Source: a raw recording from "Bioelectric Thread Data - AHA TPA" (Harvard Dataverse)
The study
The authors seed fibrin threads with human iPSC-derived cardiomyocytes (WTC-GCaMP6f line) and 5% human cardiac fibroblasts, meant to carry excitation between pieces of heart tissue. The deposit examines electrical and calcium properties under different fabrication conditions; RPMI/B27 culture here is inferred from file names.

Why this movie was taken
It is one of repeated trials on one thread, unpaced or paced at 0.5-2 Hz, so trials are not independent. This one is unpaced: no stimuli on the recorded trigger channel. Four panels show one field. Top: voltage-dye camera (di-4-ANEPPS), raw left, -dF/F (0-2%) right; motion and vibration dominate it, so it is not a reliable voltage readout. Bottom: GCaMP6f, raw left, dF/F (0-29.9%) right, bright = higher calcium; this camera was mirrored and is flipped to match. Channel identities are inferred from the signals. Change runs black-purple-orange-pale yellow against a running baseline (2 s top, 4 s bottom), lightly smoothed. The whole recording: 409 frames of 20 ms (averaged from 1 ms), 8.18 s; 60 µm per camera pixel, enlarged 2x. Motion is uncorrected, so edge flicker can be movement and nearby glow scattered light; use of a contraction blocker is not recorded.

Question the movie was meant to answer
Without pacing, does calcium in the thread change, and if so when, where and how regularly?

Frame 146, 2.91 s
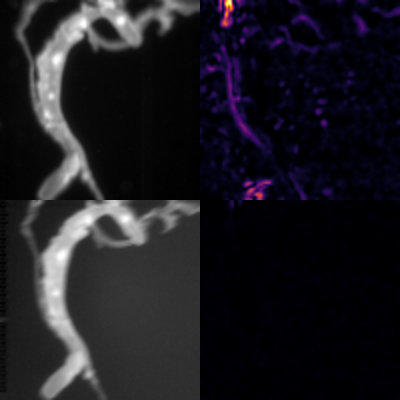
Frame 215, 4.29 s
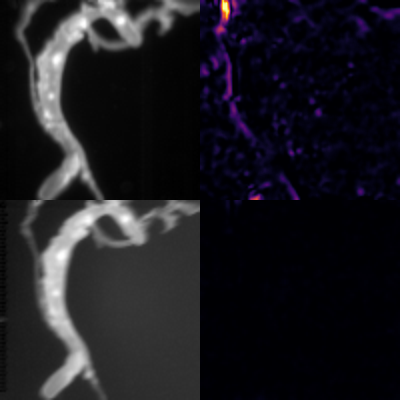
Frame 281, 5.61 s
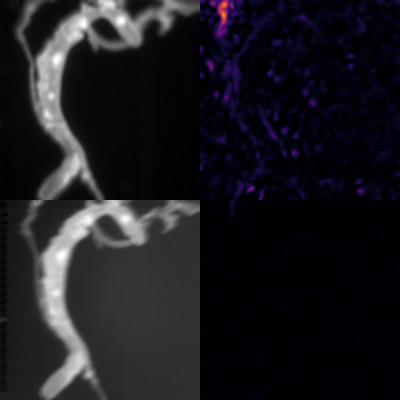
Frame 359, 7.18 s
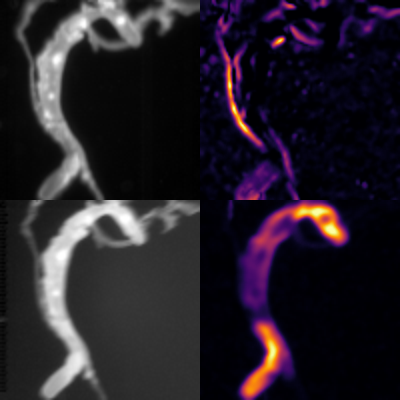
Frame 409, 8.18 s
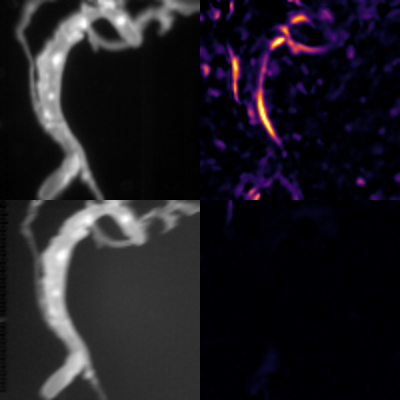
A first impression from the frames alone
The lower segment is moved by the contracting arc before it is excited, so the late crossing of the neck could be mechanically triggered. At 6.78 s GCaMP6f is high along the arc and stops sharply at the neck. The lower segment shows almost no calcium, yet its borders already carry strong displacement lines. Its calcium reaches half-peak only at about 6.95 s, some 0.37 s after the cells just above the neck. The gap is short compared with the arc, so local conduction is far slower there than the roughly 13 mm/s in the arc. Established knowledge: cardiomyocytes can be depolarised by stretch, and poorly excitable bridges can pass current electrotonically with long delay. Inference: pulling by the arc could bring the lower segment to threshold or help weak current do so. This adds a candidate to weak coupling, source-load mismatch and a second focus. The order of movement then calcium is compatible with all of them and proves none. The under 0.1 s crossing at 1.6 Hz pacing, cited in the notes, would have to be electrical or field-driven.

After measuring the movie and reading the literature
Tug before late firing; trigger role unsupported
In one spontaneous beat of one heart-cell thread the lower part was tugged about 3 micrometres before it fired about 0.4 s late, but in three other spontaneous beats it fired after 0.07-0.14 s with no tug detectable above camera noise, so the tug is real but nothing shows that it triggered the firing.

First, what could not be tested: there is no usable voltage signal, no record of a contraction blocker and no imposed pull, so the cause of the late firing is untested. What follows concerns one thread.

The thread beats once in this unpaced movie. Calcium spreads at about 12 mm/s, stalls at the neck, and appears below it 0.38-0.39 s later before spreading on at the same speed. The lower segment does move first: from 6.54 s against calcium at about 6.83 s, reaching 2-3 µm and about 0.2% lengthening. The observation stands for this beat, although the movement is a twentieth of a pixel in a flat projection.

The long delay is unusual: 0 of 26 beats in five other movies of the thread share it. In three further unpaced beats the lower segment follows after 0.14, 0.08 and 0.07 s, with no motion detected before its calcium. That negative is weak, because the detection limits were 0.6-1.5 µm and the slow beat itself had moved little more than this at the same early times. In paced movie 017 the neck is slightly lengthened, by about 0.1%, shortly before each lower calcium rise in the beat average. So I cannot say that fast crossings occur without any pull.

Two points still count against a trigger. In the slow beat, the lower segment was already pulled as much as or more than in 001 by about 0.1 s, yet waited roughly another 0.27 s. And published stretch effects were obtained with 2-5% strain (PMC9541716), at least about ten times more. Motion before calcium is expected whenever the delay is long, whatever causes it.

An electrical cause fits more easily. The lower segment always starts at its neck end in the four unpaced beats. In the slow beat neck calcium is 6.5%, against 15-18% in the three faster ones, and the origin moves about 0.9 mm towards the neck over the four trials. But these features change together in only four beats, blur mixes signals at the neck, and among paced beats delay does not track neck amplitude. Weak neck response is therefore a plausible reading, not a demonstrated one.

Delayed crossing of a poorly excitable gap is established; the nearest paper opened, PMC4217357, reviews delay across fibroblast inserts up to 300 µm. The dataset record mentions none of this. What is left as new is small: a neck in one thread whose delay varies several-fold between spontaneous trials. The tug before the late firing is real, but a triggering role is not supported and not excluded.

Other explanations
1. Mechanical trigger of the lower segment in 000 (about 7%). For: motion leads calcium by about 0.29 s, lengthening is greatest around calcium onset, and neck lengthening precedes firing in 000 and 017. Against: similar early pull without firing for a further 0.27 s or so; strain at least about ten times below the 2-5% used in PMC9541716, where stretch raised beat rate. A long delay lets motion arrive first whatever its cause.

2. Mechanical assist to weak electrical current (about 8%). Not separable here; needs a contraction blocker.

3. Independent second focus below the neck (about 7%). Against: the lower segment followed within 0.4 s in 4 of 4 unpaced beats, with one beat per 8.18 s movie; chance about 0.05 each if timing were unrelated (inference). A nearly ready lower pacemaker advanced by coupling overlaps the main explanation.

4. Display or motion artefact for the calcium delay (about 3%). Against: calcium steps of 16-28% recur in raw intensity.

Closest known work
Nearest opened: PMC4217357, a review of discontinuous conduction. Same: clear delay across a fibroblast insert, success up to 300 µm, source-sink mismatch. Differs: the work it cites used cardiomyocyte strands with deliberate inserts. Left as new: only that an accidental neck in one fibrin thread shows a delay that varies from 0.39 to 0.07 s between spontaneous trials.
PMC9541716 (opened): stretch of murine cultures. Same: the site of spontaneous origin switches, and stretch alters beat rate. Differs: 2-5% imposed strain, monolayers, no neck.
PMC5797104 (opened): theory of mechanically driven cardiomyocytes. Same: mechanical entrainment. Differs: single cells, probe, about 15 min to pace.
PMC10528042 (opened): fibrin fibres with iPSC cardiomyocytes; the passages returned report no conduction delay.
PMC6004416 (abstract only): contraction of stem-cell cardiomyocytes on fibrin microthreads; no calcium delay in the abstract.
PMC4886689 (abstract only): electrotonic conduction across scar in intact heart.

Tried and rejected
Axial gradients from small patches: rejected as strain because edges constrain mainly transverse motion and the 'strain' stayed positive while the lower segment was itself active; replaced by chords with larger patches, still indicative only. Automated upper-motion onset: unreliable because of vibration. Unmixing the neck trace: in 000 it fits 0.28 x arc + 0.17 x lower with small residual, but 001 fits nearly as well with positive weights although its neck signal is large, so the fit does not show that neck cells stayed silent; dropped as evidence. The -0.19 s pair in 013 was a pairing error, corrected to 0.138 s. Averaged-beat timing for 017 crashed in a check and was replaced by maps in a check. Neck/arc amplitude as a beat-by-beat predictor of delay: not found in paced beats. The 1 ms raw data were not available.

